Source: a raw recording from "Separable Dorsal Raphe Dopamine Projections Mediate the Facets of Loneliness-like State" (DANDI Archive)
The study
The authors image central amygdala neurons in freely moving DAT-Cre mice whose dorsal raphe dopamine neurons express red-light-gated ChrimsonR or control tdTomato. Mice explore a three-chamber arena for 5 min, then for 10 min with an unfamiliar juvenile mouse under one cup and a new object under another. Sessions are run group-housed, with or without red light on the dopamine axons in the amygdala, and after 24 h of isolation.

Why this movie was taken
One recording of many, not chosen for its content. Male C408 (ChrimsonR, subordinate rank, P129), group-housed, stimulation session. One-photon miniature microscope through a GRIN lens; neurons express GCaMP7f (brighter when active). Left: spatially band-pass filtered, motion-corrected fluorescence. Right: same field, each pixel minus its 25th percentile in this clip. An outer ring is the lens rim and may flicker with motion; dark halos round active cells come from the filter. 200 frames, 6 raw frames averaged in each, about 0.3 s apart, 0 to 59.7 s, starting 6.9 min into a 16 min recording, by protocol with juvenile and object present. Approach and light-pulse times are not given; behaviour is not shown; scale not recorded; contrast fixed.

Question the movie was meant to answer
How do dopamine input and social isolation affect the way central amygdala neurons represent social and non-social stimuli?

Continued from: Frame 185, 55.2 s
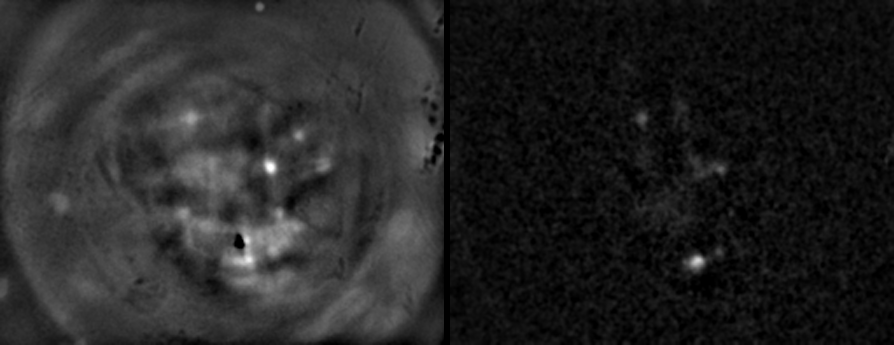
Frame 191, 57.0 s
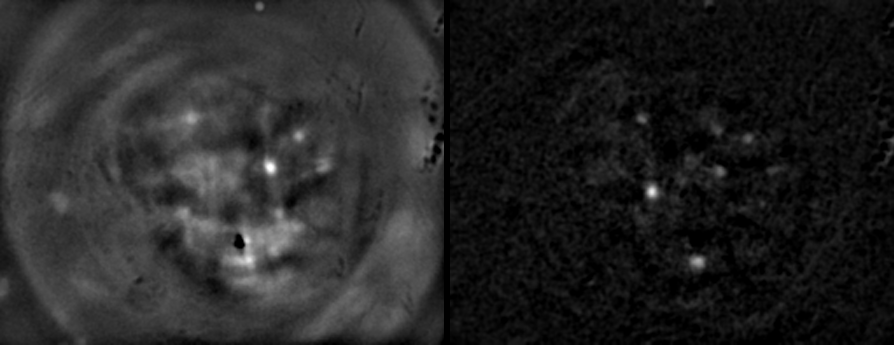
The upper neuron fires another burst, and as its calcium clears, activity appears in other neurons below it. The weak rise at 55.2 s was therefore a real onset: the soma is very bright by 55.5 s, holds to 55.8 s, then fades smoothly to under a third at 57.0 s. A band below it brightens and fades with the burst, where a line appeared in its earlier ones, so it is probably its dendrite.

At 56.1 s two more cells emerge together. One, nearer the steadily bright soma, fired once before at 7.8 s; it peaks at 56.4 s and is mostly lost by 57.0 s, probably after a brief volley. The other, which burst at 42.6 s, is still brightening at 57.0 s, suggesting longer spiking. Shared excitation with different gain, or release from local inhibition, could explain this, as could chance.

The low neuron stops fading at about 56 s and holds or rises slightly, which favours continued low-rate spiking over simple clearance. Weak upper spots at 57.0 s coincide with tissue arcs and rim flicker, so movement may explain some of them.

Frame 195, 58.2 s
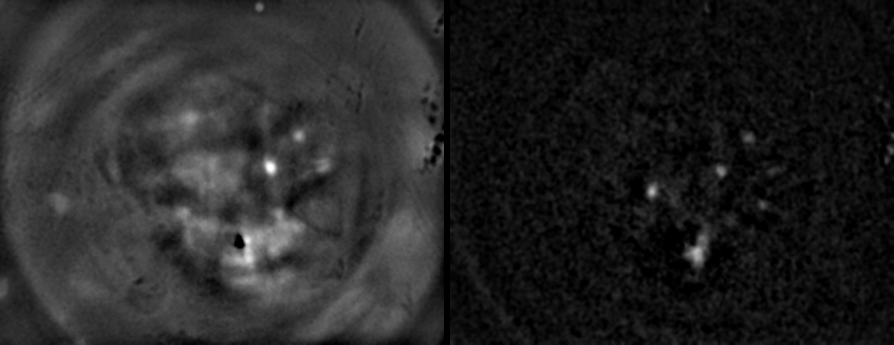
The most active neuron winds down while signal appears above the low one. The neuron recruited at 56.1 s peaks at about 57.3 s, stays very bright to 57.6 s, then dims clearly by 58.2 s; about 1.5 s of rising and sustained signal fits continued spiking that has now slowed or stopped. The upper neuron's remnant has nearly cleared by 57.9 s, completing a single burst's decay.

The low neuron holds nearly steady, then weakens at 57.9 s. At 58.2 s a bright arm appears just above it within one 0.3 s step, reaching the place of the small cell that fired at 45.6 and 48.9 s. That cell probably fires again, perhaps with a process of the low neuron. However, the arm borders a fixed dark spot and the low soma itself does not clearly recover, so a small change of focus could contribute and the arm must persist to be trusted.

Of the weak upper spots, one is a soma that is bright at rest and was raised in the first 12 s; it stays raised after the arcs fade, so it is probably weakly active and movement explains only the others. The steadily bright soma stays modestly raised.

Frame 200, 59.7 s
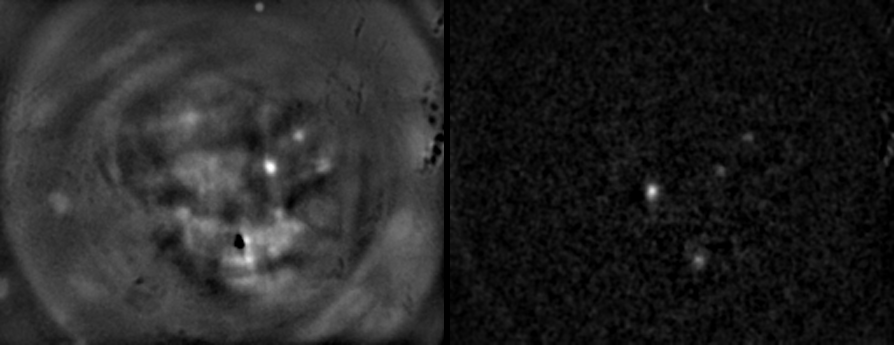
The neuron recruited at 56.1 s starts a second burst before its calcium has cleared, so its drive had only paused. Its soma dims to just over half of its peak by 58.8 s, brightens at 59.1 s and is very bright at 59.4 to 59.7 s. Such a rise needs fresh calcium entry, so spiking has resumed, probably under renewed excitation or brief release from local inhibition.

The arm above the low neuron fades in step over about 0.9 s and is gone by 59.1 s, leaving a compact, weaker soma. A smooth fade at this speed fits calcium clearing after a very short volley in the small cell there, though a brief change of focus is not excluded. The low soma holds a steady low signal, consistent with slow continued spiking.

The steadily bright soma declines gradually, so its spiking has probably slowed, and the weakly active upper cell falls only slightly. The clip ends as it began, with few cells active. It shows cell-specific, shifting activity in which several neurons fire repeatedly, but without pulse or approach times it cannot attribute this to dopamine or social contact.

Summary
The central amygdala is a mostly GABAergic network whose cells, in other work, inhibit one another locally (PMC12240933) and drive behaviour through projections. Here GCaMP7f reports their firing: a soma brightens as spikes admit calcium and dims as it is cleared. Over this minute activity was sparse: of about 20 cells that fired, no more than six were active at once. It kept changing hands, but largely among the same cells.

One neuron led at 0 s and fired again at 5.4 s, while a neighbouring pair stayed active for about 10 s. An upper neuron burst at 12.9, 15.6 and 21.9 s, stayed bright from 24.0 to 28.8 s, and burst again at 44.7 and 55.5 s. The neuron below it fired at least eight strong bursts, including 12.3, 16.8, 30.9, 40.5 and 49.5 s. A low neuron fired at 14.7, 16.5, 30.3, 41.1 and 53.1 s, and a thin forked line, probably its dendrites, lit up with most of these bursts. From 51.6 s a large low neuron and a central one became active together but ended at different times. Local inhibition was never demonstrated.

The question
This movie does not answer the question. It shows that individual neurons are active at different times and that some return repeatedly, which a cell-specific code would need, but not what they encode. Approach times are missing, so no burst can be assigned to juvenile or object. Pulse times are missing, so dopamine input cannot be linked to any change. In slices most amygdala cells received fast glutamate input from these axons (PMC4752823), yet no field-wide excitation appears here; selective or inhibitory effects remain possible. A minute from an unstimulated group-housed mouse also showed few cells active at once, so sparse activity is not a sign of stimulation. Subtracting each pixel's baseline hides steady changes. Answering it needs cells matched across sessions and aligned to behaviour and light.

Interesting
1. Activity lasted very different times: most bursts halved within about 0.6 to 1 s, but the upper neuron held for nearly 5 s (24.0 to 28.8 s) and the early pair about 10 s. The upper neuron did both, so lasting input must matter, not cell type alone. The difference is fairly certain, its cause unknown. Test with cell-type-specific GCaMP and slice recordings of the same types.

2. The steadily bright soma changed slowly: it sank from 0 s to its lowest near 9.6 s, climbed from about 19 to 23 s, stayed raised, dipped again to 47.4 s and partly recovered by 52 s. It may be a tonically firing cell following arousal or internal state. Confidence is moderate to low, since its level partly follows lens-rim position and focus could contribute. Test against unfiltered traces, head motion and pupil or heart rate.

3. Neighbours sometimes became active together or in turn (21.9 to 24.6 s, 51.6 to 53.1 s), which would suggest shared input. Over the minute, however, near pairs overlapped no more than chance when burst times were shuffled. With so few bursts, weak coupling could be missed. Test with the whole recording, then paired recordings.

